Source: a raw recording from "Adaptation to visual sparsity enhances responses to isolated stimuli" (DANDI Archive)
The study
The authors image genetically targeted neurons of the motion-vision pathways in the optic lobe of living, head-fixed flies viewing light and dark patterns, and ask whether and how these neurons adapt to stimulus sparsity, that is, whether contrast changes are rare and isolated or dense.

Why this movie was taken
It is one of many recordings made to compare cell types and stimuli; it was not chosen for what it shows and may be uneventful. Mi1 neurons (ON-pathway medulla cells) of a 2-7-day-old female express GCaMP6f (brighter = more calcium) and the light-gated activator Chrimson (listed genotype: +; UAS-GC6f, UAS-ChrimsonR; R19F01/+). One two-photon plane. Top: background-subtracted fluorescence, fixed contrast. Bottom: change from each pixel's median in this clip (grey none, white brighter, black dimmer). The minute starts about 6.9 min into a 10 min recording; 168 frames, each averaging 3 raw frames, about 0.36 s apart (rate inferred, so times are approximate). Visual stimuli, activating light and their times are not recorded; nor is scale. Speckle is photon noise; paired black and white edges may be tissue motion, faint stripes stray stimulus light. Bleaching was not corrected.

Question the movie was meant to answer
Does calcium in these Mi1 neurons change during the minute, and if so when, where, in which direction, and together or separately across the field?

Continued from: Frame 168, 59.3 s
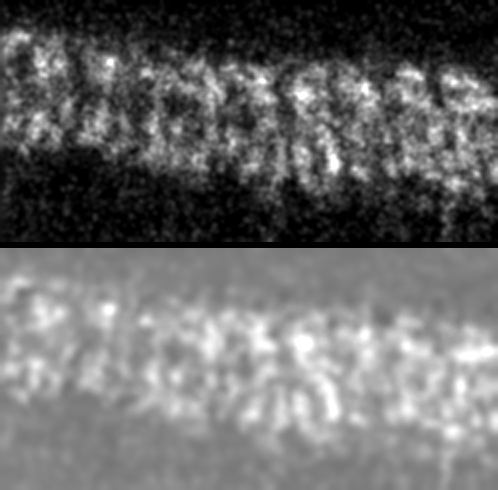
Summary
Mi1 neurons repeat once per visual column and carry ON signals through the medulla to T4 cells. In other work, brightening relieves them of L1's glutamatergic inhibition, and their largely graded depolarization admits calcium. Here calcium stayed near rest until about 12 s, rose weakly across the row (up to nearly 20%) from 12.8 to about 17 s, and sank again. Between 24.8 and 25.9 s it stepped up along the whole row and held a plateau until 39.8 s: central upper arbors more than doubled and then eased, right-end columns gained about half, the left end about a quarter. It fell abruptly from 40.1 s and reached rest by about 42 s, centre last. Central and right columns then sat below their earlier rest until about 53 s. From 55.0 s a second shared rise reached about 80% by 59.3 s, with the left end fully involved. A fly listed without Chrimson, recorded at the same point of its session, rises and falls at nearly the same moments, so scheduled visual stimulation probably drove both large rises.

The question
Yes, largely answered. Calcium increases strongly twice, at 25.2-39.8 s (row mean about 36-64% above rest) and from 55.0 s to the end, and weakly once, at 12.8-17 s. The direction is up each time, at both arbor levels; between the two large rises calcium lies up to about 15% below its earlier rest. The row acts together in time: half-rise comes within about 0.5 s across columns, and half-fall within about 1.3 s, right and left ends first and centre last. It acts unequally in size, most in the centre in the first rise and more evenly in the second. Tissue shifts were small and the arbors did not sharpen, so movement or focus explains little of either large rise, though it colours single-frame hotspots. The stimulus itself, any added Chrimson effect and adaptation to sparsity cannot be judged, because no stimulus record exists.

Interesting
1. A 15 s plateau with matching timing in another fly. Calcium steps up at 25.2 s, drops at 40.1 s and rises again 15 s later, and Mi1 cells listed without Chrimson change at about 25.1, 40.2 and 54.9 s. In other work, Mi1 calcium settles to a plateau within 2 s of a light step (PMC6845231). Fairly sure this is a visual schedule; unsure whether it was steady light or dense contrast. Unusual background gradients at 40.1 and 55.0 s may be the screen changing. Test: align with stimulus logs.

2. Decline within the plateau and a dip after it. Central upper arbors ease from about 125% to 70% above rest, then central and right columns undershoot while the left end does not. This may be adaptation in Mi1 or its inputs, inhibition by darkness, or bleaching of the brightest terminals; the partial recovery before 55 s argues against bleaching alone. Moderate confidence. Test: repeat identical epochs with a calcium-insensitive red marker alongside.

3. Unequal columns. The left end gains about a quarter in the first rise but about 60% by the end of the second. Stimulus content, receptive-field position or uneven Chrimson drive could each differ between the two. Low confidence in the cause. Test: map each column's receptive field, then compare both epochs with and without activating light.

